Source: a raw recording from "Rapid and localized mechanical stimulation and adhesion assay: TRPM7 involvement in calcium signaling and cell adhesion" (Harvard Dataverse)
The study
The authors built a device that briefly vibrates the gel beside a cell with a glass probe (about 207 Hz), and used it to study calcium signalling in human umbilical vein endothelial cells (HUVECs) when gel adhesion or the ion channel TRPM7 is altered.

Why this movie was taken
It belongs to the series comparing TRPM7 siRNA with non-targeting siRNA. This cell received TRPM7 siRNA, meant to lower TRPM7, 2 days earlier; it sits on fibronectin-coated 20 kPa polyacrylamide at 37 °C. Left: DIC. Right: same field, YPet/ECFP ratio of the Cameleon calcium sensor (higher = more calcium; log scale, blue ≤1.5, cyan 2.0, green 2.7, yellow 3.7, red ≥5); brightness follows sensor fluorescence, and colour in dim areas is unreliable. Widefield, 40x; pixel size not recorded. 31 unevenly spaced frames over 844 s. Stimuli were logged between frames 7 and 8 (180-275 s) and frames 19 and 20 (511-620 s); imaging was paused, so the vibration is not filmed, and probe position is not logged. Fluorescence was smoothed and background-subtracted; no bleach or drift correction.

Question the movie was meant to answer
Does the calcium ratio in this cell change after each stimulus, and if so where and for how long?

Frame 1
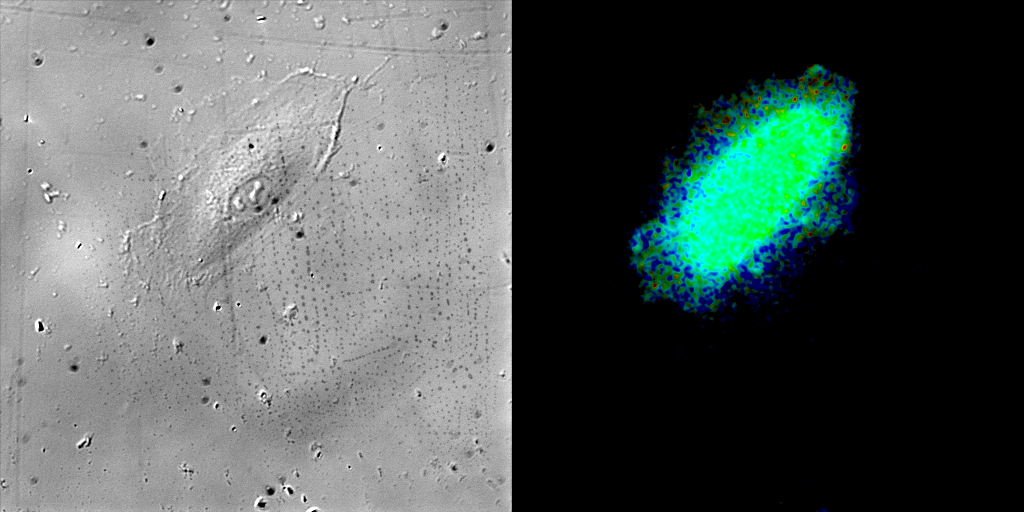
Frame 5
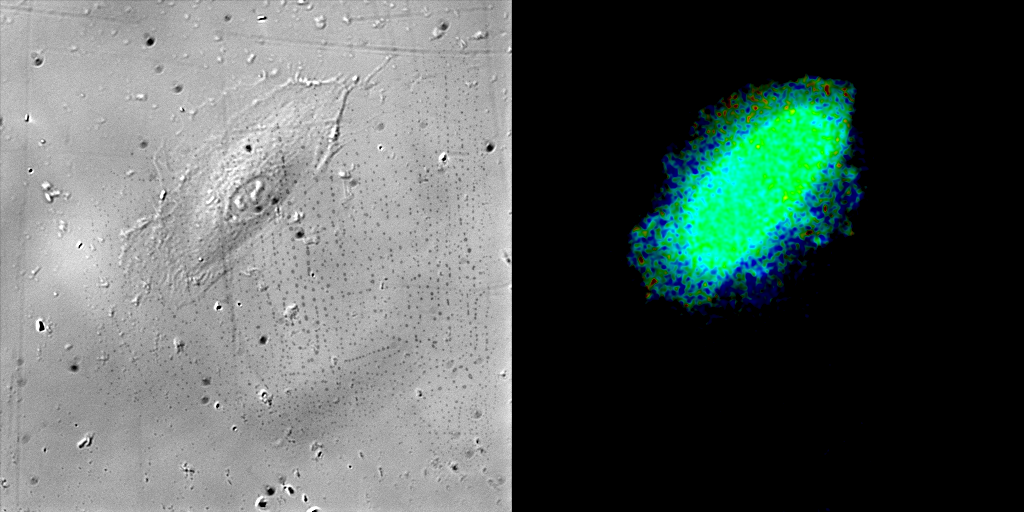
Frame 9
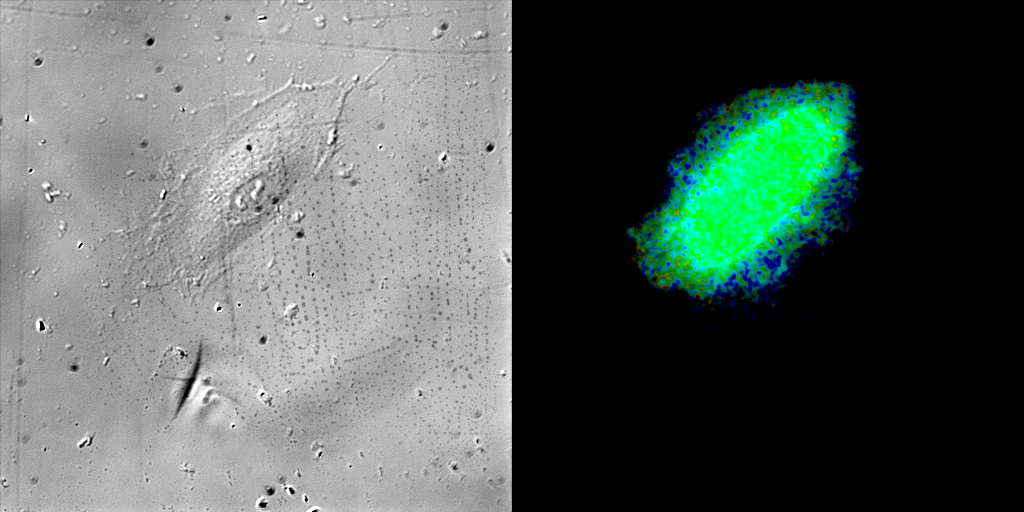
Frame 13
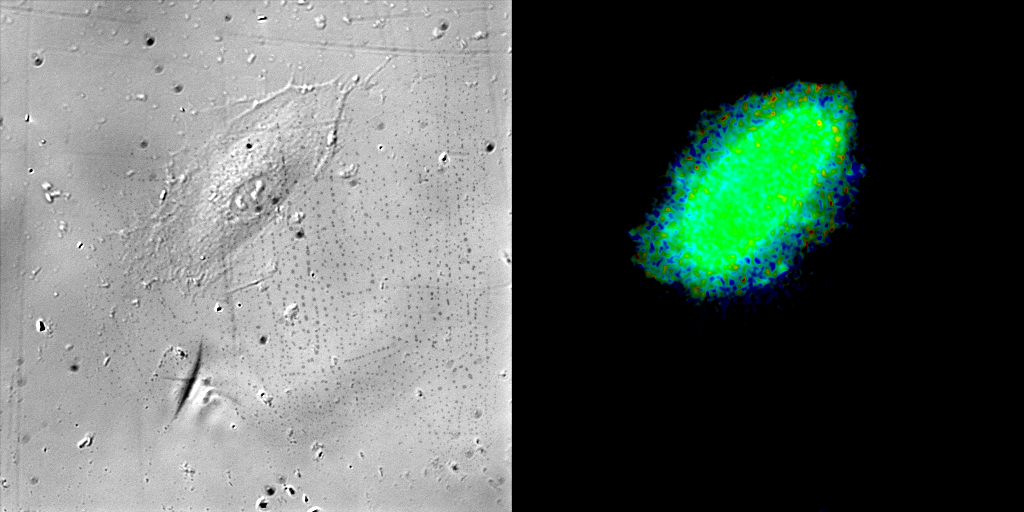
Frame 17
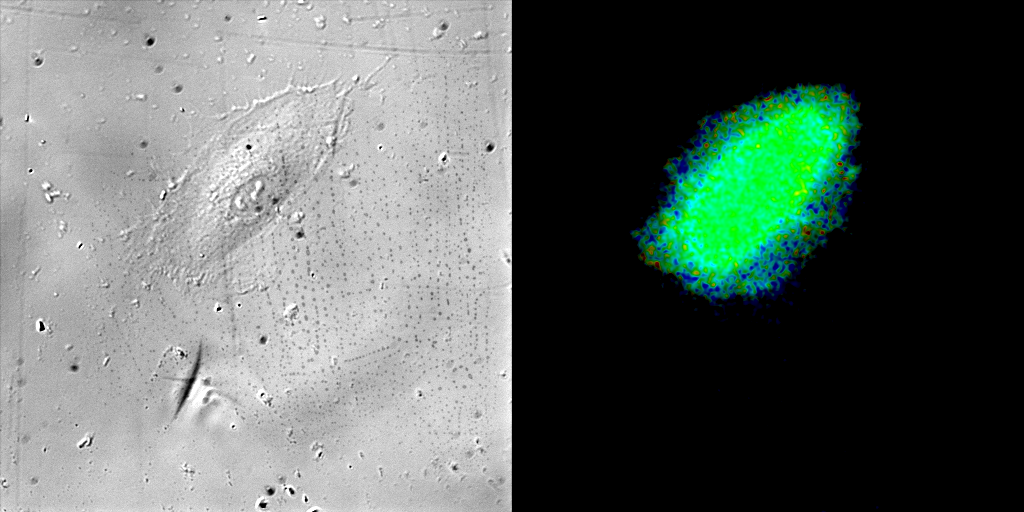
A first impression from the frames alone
Graded calcium rise at the end nearest the gel damage that reverses the resting gradient and fades within seconds. Seen: after the first pause the near end rises about 20%, to about 2.6 and nearly 3 at its tip. The far end rises only 2-3%. High-ratio specks cluster at the near tip in frame 8, thin out in frame 9 and are mostly gone by frame 12. Established: many HUVEC responses to this kind of stimulus spread over the whole cell, and local ones suggest little ER amplification. Inference: channels near loaded adhesions let calcium in locally and pumps cleared it before release became regenerative. Alternatives are a larger surface-to-volume ratio in the thin end, which would exaggerate any uniform entry there, a brief membrane leak, or the tail of a wave whose global phase was missed. One event in one cell, with no known degree of knockdown.

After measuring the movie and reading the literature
Calcium rises mainly beside the vibrated gel
After the first of two stimuli to the gel beside this blood-vessel cell, calcium rose by a fifth to nearly a third at the end nearest the gel damage and hardly at all at the far end, and most of it faded within about ten seconds; the study's authors already describe this as their typical response.

A cell pulled at one end might let calcium in only there, or turn a trickle into a wave through its stores. What cannot be tested here comes first: there is no calcium-free medium, store block, dye or second probe position, and the two raw channels were not available. So cause and mechanism are inferred.

What is seen occurred after 1 of 2 stimuli. At rest the sensor ratio is lower at the lower-left end. In frame 8, beside a new gel crease, the near tip has gone from 1.99 to 2.60 and the far end only from 2.30 to 2.34. By thirds the rises are 20.5, 8.8 and 2.5%, against scatter of 1-1.5%. Six seconds later the near rise has halved. After the second stimulus the ratio did not rise.

Could the processing have made it? The video is smoothed, background-subtracted per frame, colour-coded and clamped. Using only pixels bright throughout frames 5-13, the near tip still gains 24.7% and the far tip 3.0%; clamping and movement are small. Dimness does contribute, up to about 10 points, and both flanks rise by 8-12%, so the exact size at the thin tip is soft. The direction is not. The far end's 2-3% may be a step caused by the pause: in another movie a neighbour stepped 5-6% evenly. This recording was not chosen for showing the effect.

Two measurements complicate 'fades within seconds'. A small near-end excess lasts to the end, and the whole cell rises again from 331 s. The near lobe also shrinks and dims across the pause, which retraction explains but wounding could too.

Across 8 stimuli in six movies, 4 gave a clear near-biased rise, 1 a marginal one and 3 none. The clear cases include both control-siRNA movies, so nothing ties the pattern to TRPM7. Three of the four spread or evened out afterwards; only the main cell stayed graded in the first seconds.

The source paper states that the response is typically a transient rise mostly close to the probe and weaker farther away, and links it to local strain. The group's 2011 paper called a response local when far/near was below one half, saw that in 20% of controls, and found that blocking phospholipase C or emptying stores made it the majority. By that measure this cell, at 0.12, is local. Influx without amplification is the best account, at about 65%; a wave missed in the 95 s pause, a thin-end effect and a brief leak remain open. Nothing beyond this cell's numbers is new.

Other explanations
1. Tail of a wider wave missed in the pause, about 15%. For: D1C8 went from gradient to even in 6 s; flanks and middle are raised; timing unlogged. Against: the D1C8 signal lasted tens of seconds after becoming even; here the far end is +2.5-3% at the first frame.
2. Thin end exaggerating uniform entry, about 8% as sole cause; probably contributes. For: dimness adds up to about 10 points. Against: position carries more; matched brightness classes keep the gradient; the dim far tip rises 3%; two broad cell ends, D1C1 control and D1C3, also show it.
3. Brief membrane leak or wounding, about 9%. For: gel torn nearby; near-tip area fell 15% across the pause and near-tip brightness fell 6 then 15%. Against: middle and far sensor brightness kept, fast partial recovery, cell intact in DIC. Retraction would also dim the tip. No dye.
4. Artefact, about 3% for the frame-8 gradient. The 2-3% far rise could be a pause or illumination step: a neighbour in D1C3 stepped 5-6% evenly.

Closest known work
Nearest: PMC4422584 (opened), same archive, device and series; states the local graded transient as typical. Left over: only this cell's numbers and the reversed resting gradient, which follow from the stated result.
PMC3203865 (opened): same group, HUVEC, same sensor, lateral vibration at about 140 Hz; 80% global, 20% local, local meaning far/near below 0.5. Our 0.12 would be local. Drug tests support influx then PLC/ER amplification. Different device, no siRNA.
PMC4168753 (opened, passages): osteoblasts indented by AFM; deformation gives local transients, micro-injury global ones. Different cell and stimulus; weakly against wounding here.
PMC4569416 (correction): tried, not available.

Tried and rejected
Background or dimness as sole cause: rejected, but dimness does contribute. Vanishing lobe pixels as cause: rejected by the stable-pixel mask. Lateral drift and colour clamping: too small. TRPM7 specificity: rejected as a claim. Specks as discrete events: not supported at this noise level. Corrected from the first draft: flanks do rise, about a third to a half as much as the near tip; D1C3 had mixed two cells and was re-measured; near-tip brightness does fall. Stimulus-driven retraction: area falls faster after stimulus 1 but was already falling; left as a lead. Whole-cell rise at 331 s: cause not tested. DIC shift for NONTARG 0511 D1C1 (180 px) is a false registration after an illumination change; fluorescence shift is 3 px. One script failed on a variable name, rerun in a check. Three searches.

